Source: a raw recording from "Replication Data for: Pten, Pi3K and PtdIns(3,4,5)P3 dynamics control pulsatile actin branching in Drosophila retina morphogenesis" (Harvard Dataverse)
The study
The authors film living Drosophila retinas (pupal, inferred; exact age not recorded) by confocal microscopy, comparing wild-type eyes with eyes altered in Pten, Pi3K or Rac, using reporters of junctions, F-actin, myosin II, Abi, PIP3 and other proteins. Pi3K makes the lipid PIP3 and Pten removes it. In general, each ommatidium has four cone cells inside two primary pigment cells, surrounded by lattice cells and bristles.

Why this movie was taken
It is one of several recordings of the same reporter in pten3 mutant, wild-type and Pi3K21B mutant eyes. This eye is mutant for pten3 (EGUF method), seen face-on. Grey is ubi-GFP::Abi, a WAVE regulatory complex subunit. There are 65 frames; the interval is not recorded but inferred to be 1 min. Listed scale 0.140 µm per pixel; frames shown were downscaled. No stimulus is recorded. Stacks were z-aligned, Gaussian-smoothed, projected and drift-corrected; black margins are padding. Depth is lost, and because the eye is curved and the slab thin, dark edges, changes in visible area or fading can reflect focus drift or bleaching. Brightness is not comparable between movies.

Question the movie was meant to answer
How is Abi distributed in the cells of a pten3 mutant retina, and does this change over time?

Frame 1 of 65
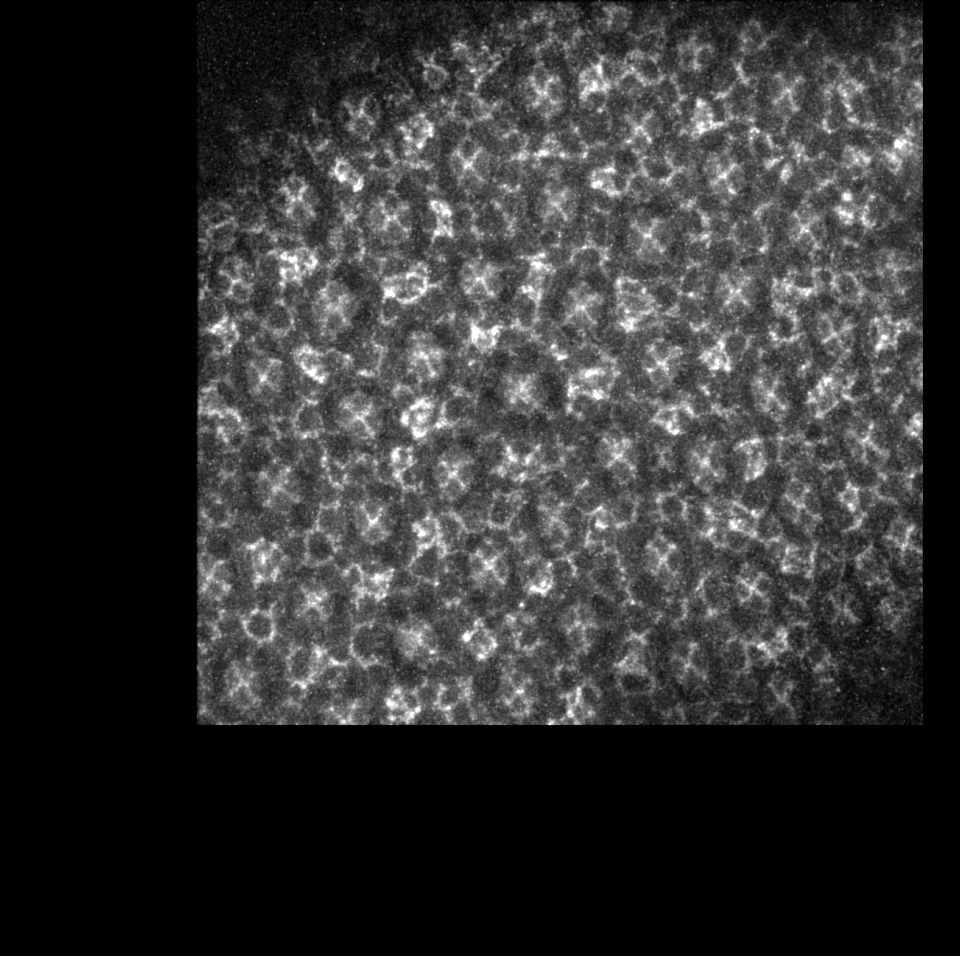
The pupal retina is an epithelium of repeating ommatidia: four cone cells enclosed by two primary pigment cells, with lattice cells and bristles filling the spaces between units. These cells shape their contacts by balancing actomyosin tension, which shortens them, against branched actin, which pushes membranes outward and can expand contacts. Abi belongs to the WAVE complex, which, when activated by Rac, turns on Arp2/3 to build branched actin. In other cells PIP3 helps recruit and activate this pathway. Pten normally removes PIP3, so this mutant eye probably carries excess PIP3, and the movie asks where Abi then sits and whether it moves.

At the start, Abi is already unevenly distributed. Each cone cell quartet concentrates it along the contacts where the four cells meet, giving a star or cross at the ommatidial core. The surrounding primary pigment cells appear Abi-poor, forming a darker zone. Between ommatidia, Abi outlines lattice cells or bristle-group cells and piles up in patches, with some cells far richer than their neighbours. Those patches could be sites of active protrusion, but Abi marks the complex's location, not its activity, and one frame cannot show whether they are transient. The spacing of the ommatidia looks somewhat irregular, though without a wild-type eye here I can't attribute that to Pten loss.

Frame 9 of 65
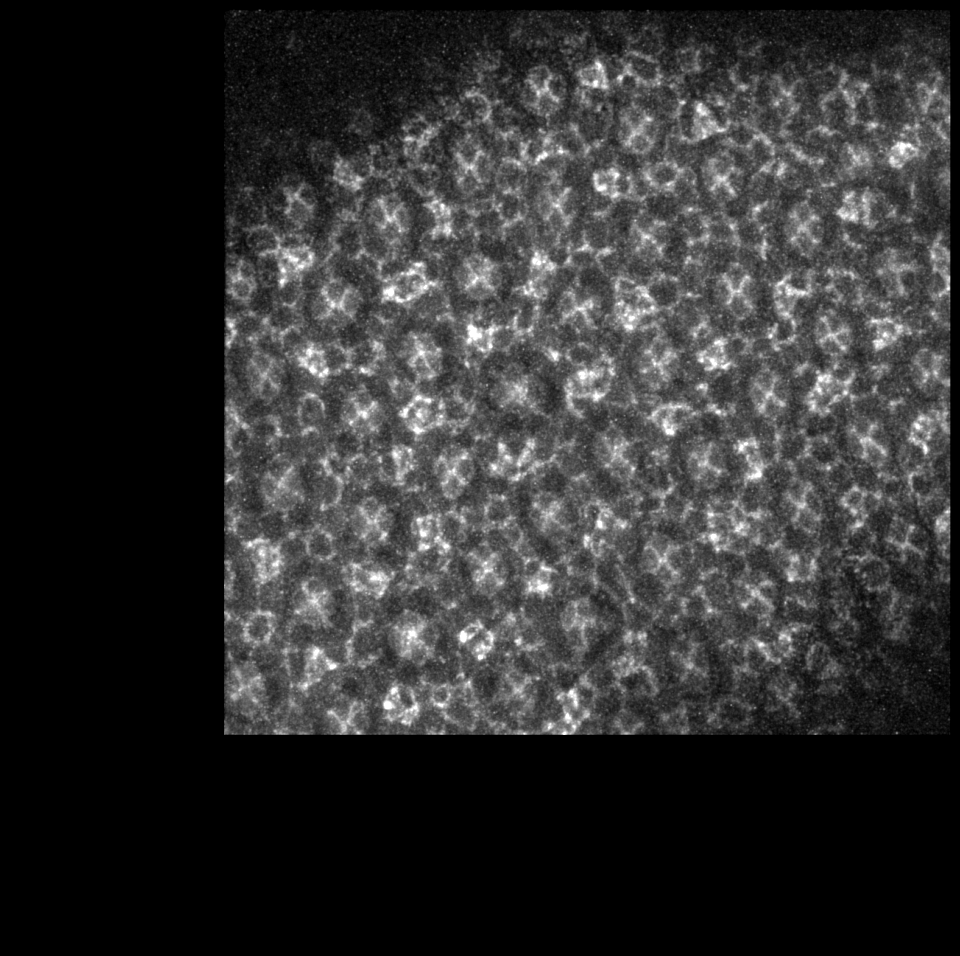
The mutant epithelium keeps its cell arrangement over these roughly 8 minutes (inferred interval), while Abi is redistributed on a finer scale within it. Nearly all the Abi-rich clusters between ommatidia are still in the same places relative to their neighbouring cone cell quartets. This persistence suggests that the strong enrichment is a lasting property of particular cells, probably bristle-group cells, rather than brief protrusive bursts.

Within those clusters, the brightest spots and the links between them change from frame to frame, as do stretches of the fainter lattice outlines. WAVE complex cycling on and off the cortex would produce such changes, as pulses of branched actin assembly come and go at contacts, but small focus shifts could mimic them and I see no clear rhythm.

The cone cells keep Abi on their shared contacts. Some crosses sharpen while others blur, most likely because the curved surface moves through the thin slab. No clear neighbour exchange is visible.

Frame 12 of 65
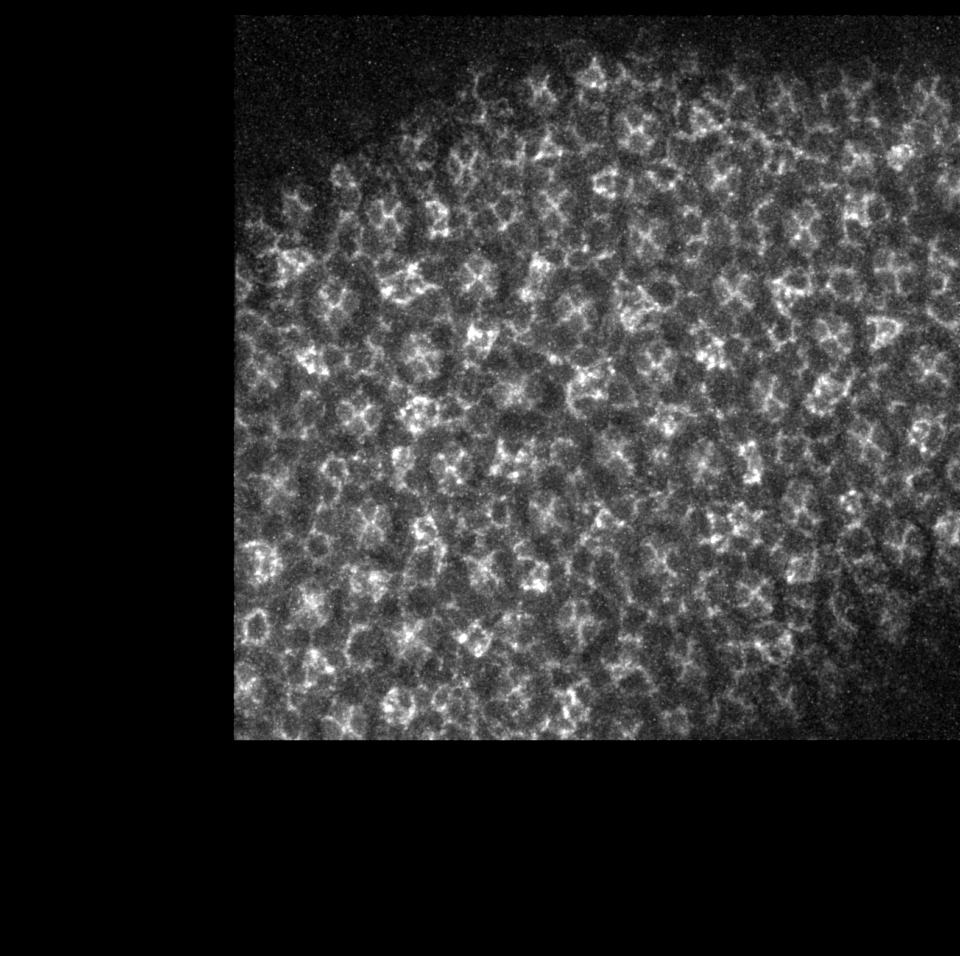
Individual cells are changing where Abi sits along their borders within minutes, while the tissue-wide pattern holds. The clearest case is an interommatidial cell beside an Abi-rich cluster. Its border showed as an outline around frames 5 to 7, was a diffuse patch at frame 9, became a partial outline a minute later, and is now a nearly continuous elongated loop, so the border is regaining Abi rather than acquiring it for the first time. Because the outline persists through consecutive frames, it is more than single-frame flicker. Local recruitment of WAVE complex to that cell's cortex, or to its neighbours' side of the contact, could produce it and would position branched actin to push or lengthen the contact. A small depth shift could also bring the border into view, and I can't measure any contact expansion here.

The richest clusters stay in place while their internal bright spots rearrange, supporting stable cell-level enrichment with faster exchange inside. Cone cells still hold Abi on their shared contacts; many crosses look crisper, probably through focus. Nothing suggests a coordinated wave across the eye.

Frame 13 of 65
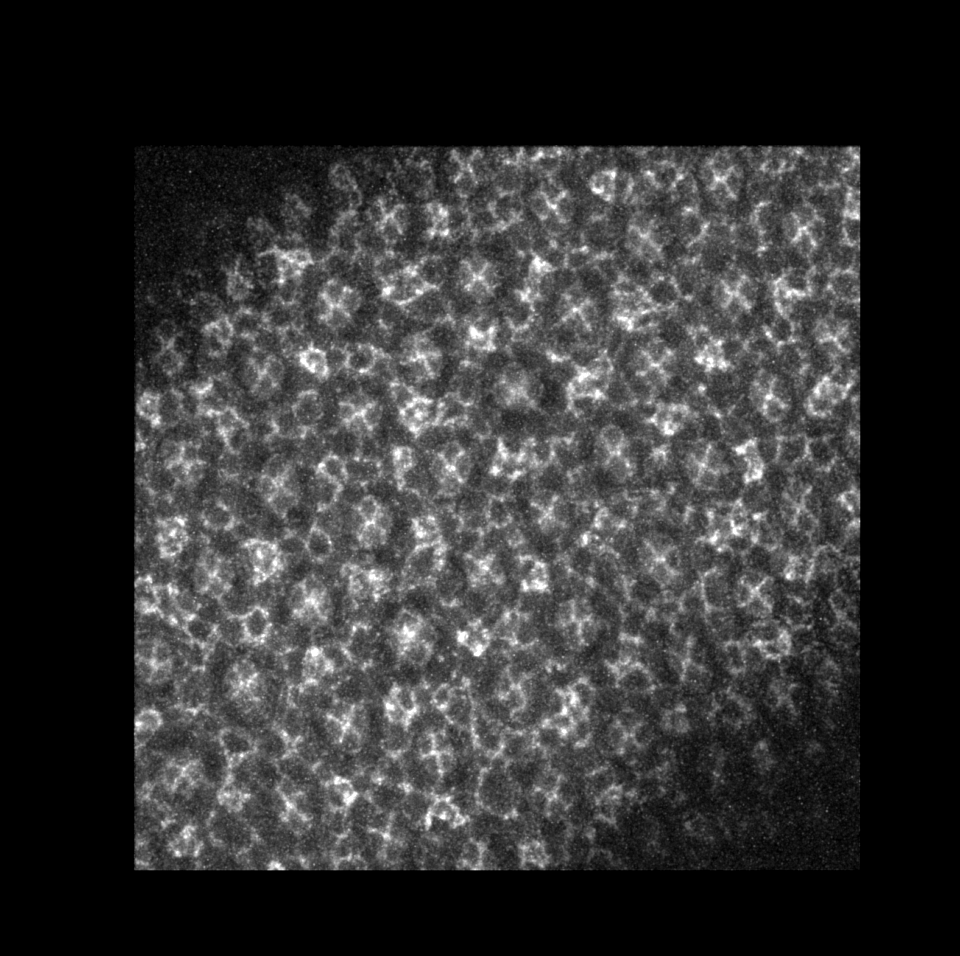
The retina has not moved or reorganised here: the recorded field was re-centred, bringing new ommatidia into view at one side while others were lost. Cells present in both frames keep their neighbours, so the apparent jump is not tissue flow, and the true gap may exceed the inferred minute.

The newly visible ommatidia repeat the same pattern. Cone cells hold Abi on their shared contacts, primary pigment cells are Abi-poor, and scattered cells between ommatidia carry dense patches. This cell-type bias therefore extends across more of the mutant eye.

In the shared region, one small interommatidial cell keeps its Abi-rich ring, and most clusters stay put while their bright spots rearrange. Elsewhere a broad arc around another interommatidial cell has weakened. Cone cell crosses vary one by one, some crisper and some softer, with no general blurring; the diffuse quartet near the centre was already diffuse from the start. The focal plane therefore seems little changed for the cone cells, but a single frame after a repositioning is too little to call the weakened arc a loss of WAVE complex.

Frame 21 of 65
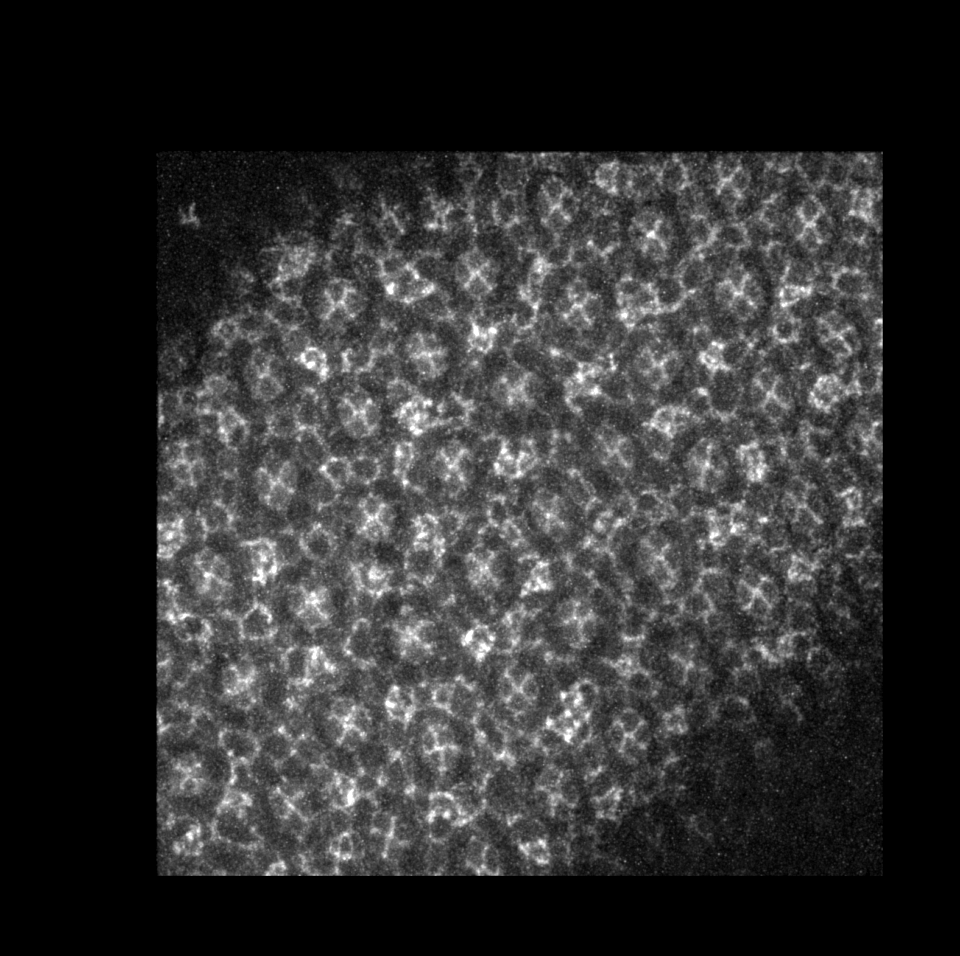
The mutant retina holds its Abi pattern for about eight more minutes (inferred interval), while Abi keeps redistributing within individual cells. Nearly every rich cluster between ommatidia stays beside the same cone cell quartet, and I see no clear neighbour exchange, so these cells' bias toward high Abi still looks lasting.

Contact-level Abi changes faster. Beside one persistent cluster, an interommatidial cell's border gathers into a nearly complete oval midway through the interval, then loses part of it by the end. A nearby small cell keeps a ring throughout, but its strength rises and falls. WAVE complex exchanging at the cortex could allow short bouts of branched actin assembly without changing the cell-level pattern, though depth shifts could contribute.

Cone cell crosses become gradually more distinct over these minutes. A central quartet that had been a diffuse patch since the start resolves into four separate contacts little by little, not in one step. That slow change fits the cone cell surfaces drifting into better focus, although Abi concentrating onto the contacts could look the same.

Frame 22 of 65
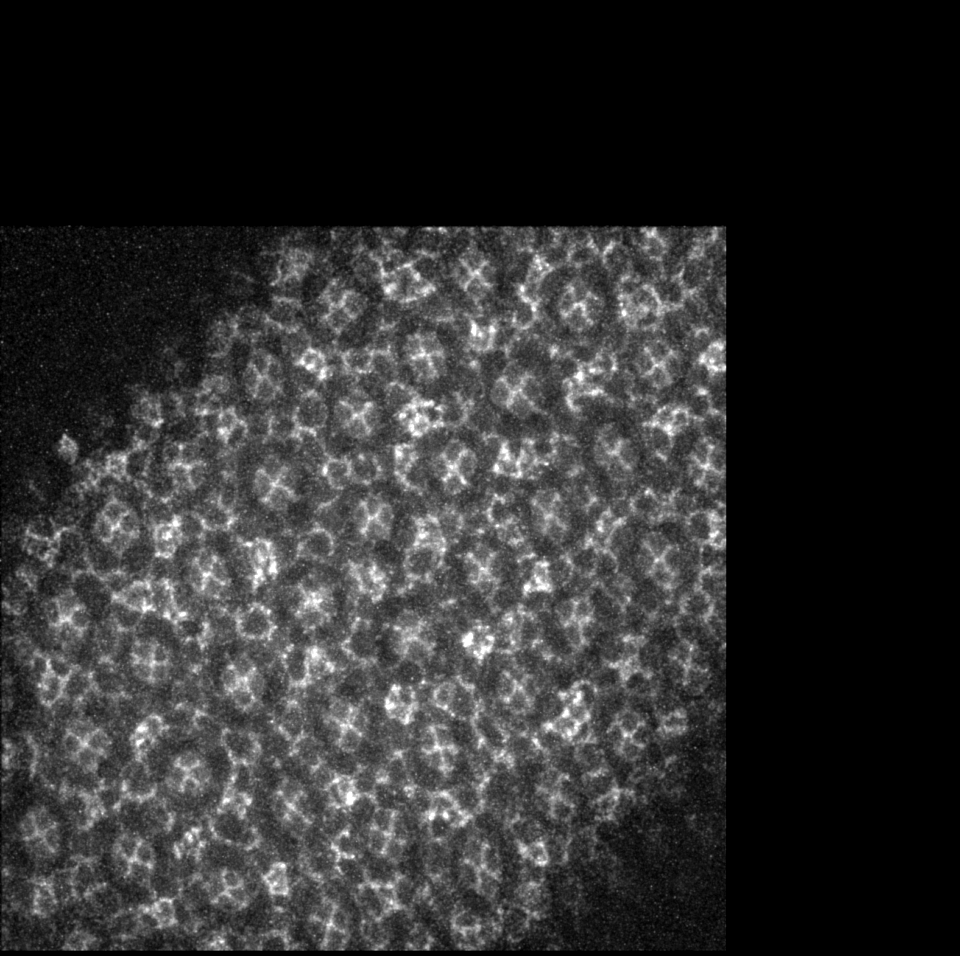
The mutant retina shows no real rearrangement here. The microscope field was re-centred a second time, so the ommatidia lost on one side and gained on the other reflect sampling, not tissue flow. Cells present in both frames keep their neighbours, and the true gap may again exceed the inferred minute.

The newly exposed ommatidia show the same Abi bias: cone cells carry it on their shared contacts, the primary pigment cells around them are poor in it, and only some interommatidial cells are densely enriched. This makes it less likely that the pattern is peculiar to one patch of this eye.

In the shared region, the rich clusters and several small Abi-outlined cells persist, while bright spots within clusters are rearranged. Several cone cell quartets, including one that was long a diffuse patch, show crisp crosses. Most of that sharpening built up over the preceding ten minutes, with only a small further gain at the reset, so slow focus drift explains it more simply than a sudden, synchronous recruitment of WAVE complex.

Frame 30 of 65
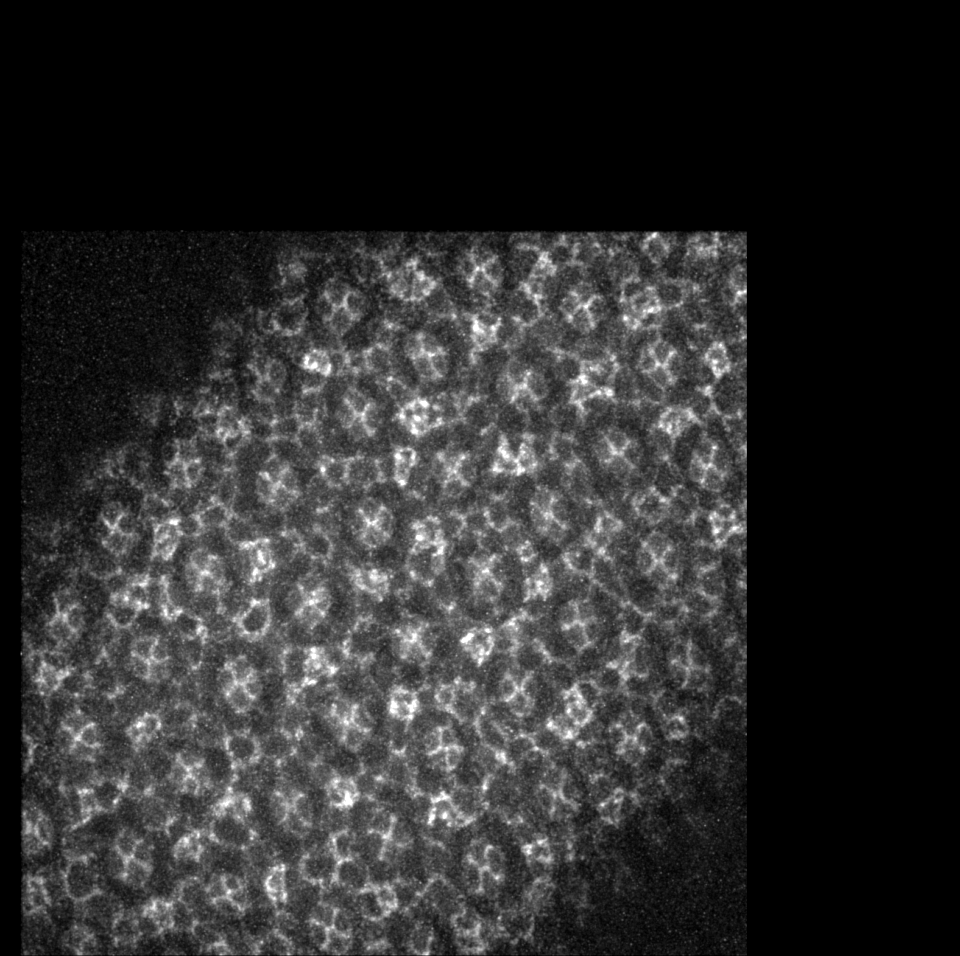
The mutant epithelium keeps its cell-level Abi bias over about eight more minutes (inferred interval), while Abi is rearranged along the borders of individual interommatidial cells. The rich clusters remain beside the same cone cell quartets, and no neighbour exchange is clear.

Next to one quartet, a cell starts with a loose, patchy arc of Abi, which resolves late in the interval into a compact, narrow outline. In a second cluster, an arm of Abi reaching along a neighbouring border is sharp midway, then shortens as Abi becomes more prominent on other arms. A thin ring around another cell weakens, while a nearby ring persists and becomes more angular. These changes differ from cell to cell, which fits WAVE complex being recruited and released contact by contact, probably relocating branched actin assembly. Tilt and depth shifts could still contribute.

Cone cells retain Abi on their shared contacts, with some crosses sharpening as others dim. Tissue fading along the curved edge is probably focus, not Abi loss.

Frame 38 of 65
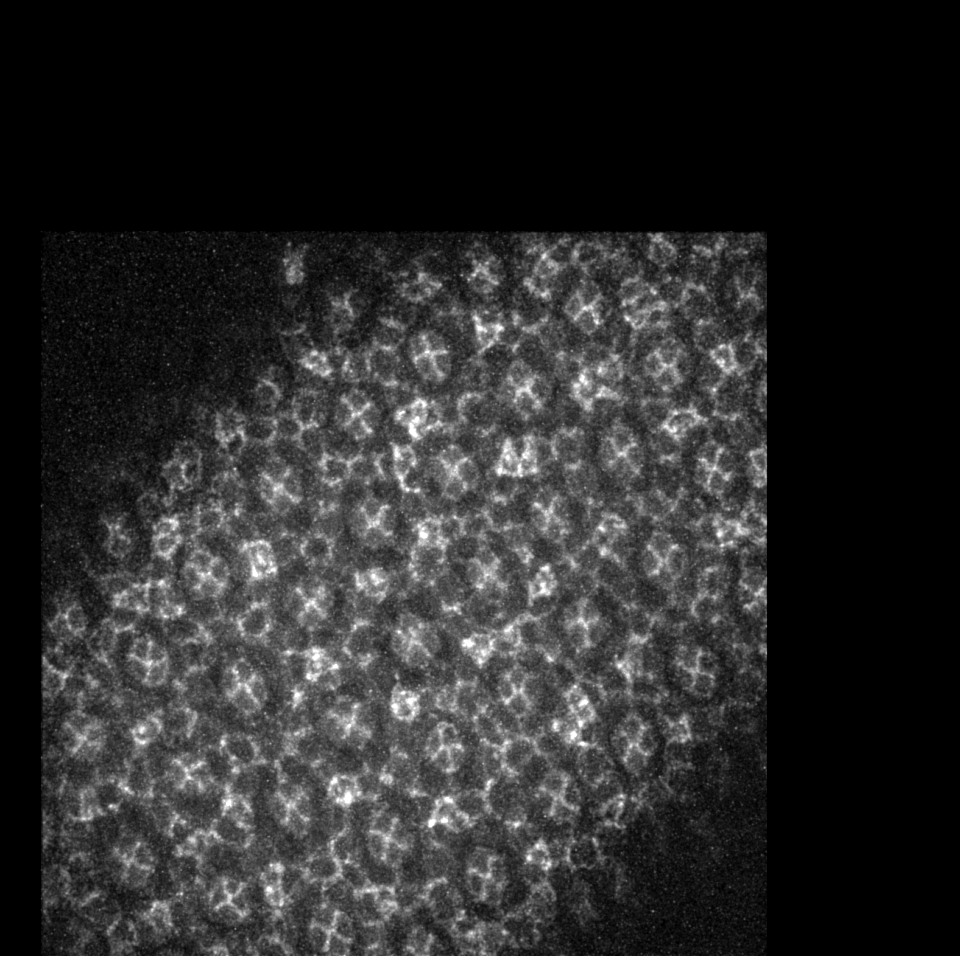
The mutant retina keeps its cell-level Abi bias for about eight more minutes (inferred interval), but one rich cluster near the centre of the eye changes shape. It stays compact until about frame 32; then a bright arm appears beside it along a neighbouring border that already carried patches of Abi, and from about frame 35 cluster and arm form one continuous streak roughly twice the cluster's former length, which lasts to the end. WAVE complex spreading along that contact could do this, moving branched actin assembly with it, but so could a bristle-group cell stretching; no membrane marker separates the two.

Other rich clusters stay beside the same cone cell quartets, with no clear neighbour exchange. A two-armed cluster, already split at the start, opens into two clear Abi-lined compartments from about midway, probably two neighbouring cells or lobes. Beside the next quartet, a narrow outline gains a distinct tail along an adjoining border. Meanwhile, a previously strong ring becomes gapped and ends fainter. Opposite changes in different cells favour local WAVE complex exchange over bleaching or a tissue-wide signal, though depth shifts could still contribute.

Cone cells retain Abi on their shared contacts; further fading at the curved edge fits focus drift.

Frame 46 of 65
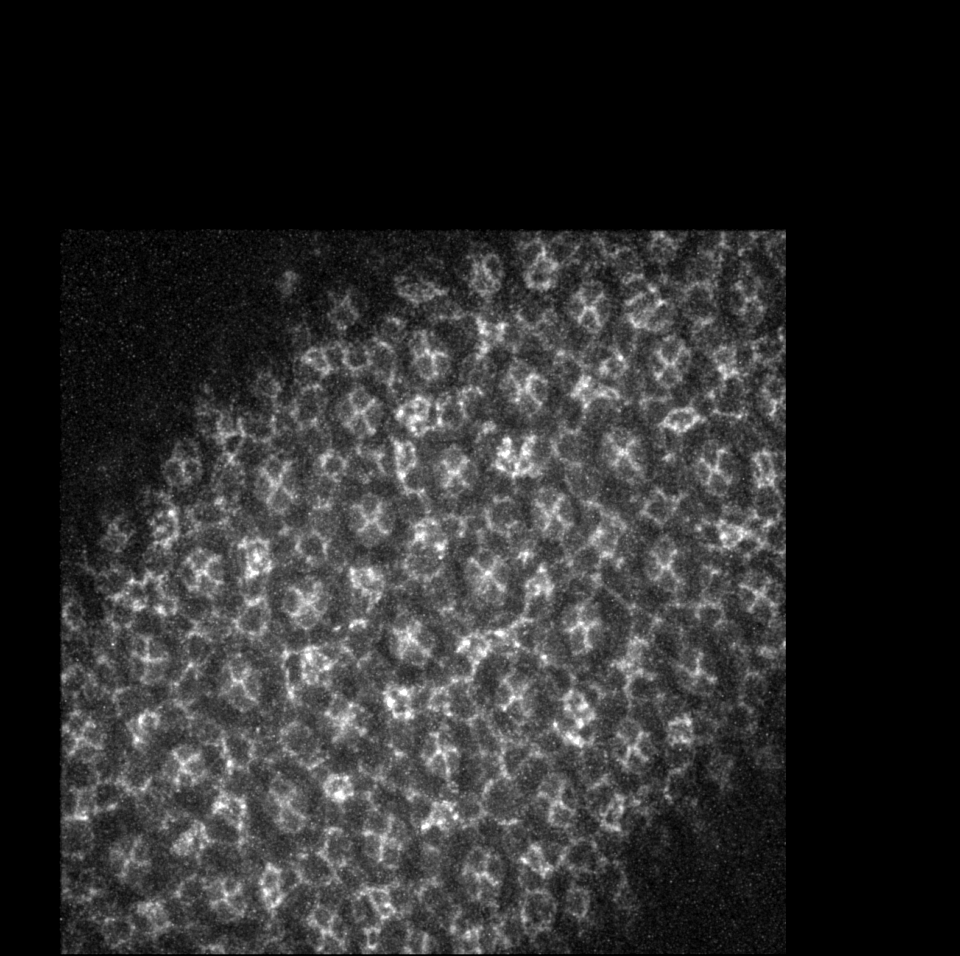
The mutant retina still holds its cell-level Abi bias after about eight more minutes (inferred interval): rich clusters stay beside the same cone cell quartets, and no neighbour exchange is clear. Midway, however, the recorded depth changes. Within one frame, at frame 42, tissue returns along both curved edges, enlarging the visible retina by about 5%, while most cone cell crosses blur together. So sudden a change in the whole field means that the slab was refocused or the eye shifted in depth, not that WAVE complex moved in every cell at once. It also shows that cross sharpness and edge brightness here depend on depth.

Abi changes around that step need care. The two-compartment cluster turns granular and ends with broken, spotty walls, though its two arms remain, so depth alone could explain the loss of its clear outlines. The elongated central cluster shortens before the step, survives it, and then lengthens again, with a thin second strand linking to it in the last two minutes; because this reverses on both sides of the step, local exchange of WAVE complex or cell stretching is more likely. A patchy interommatidial cell ends with a closed, lens-shaped outline, and the elongated outline with a tail persists throughout.

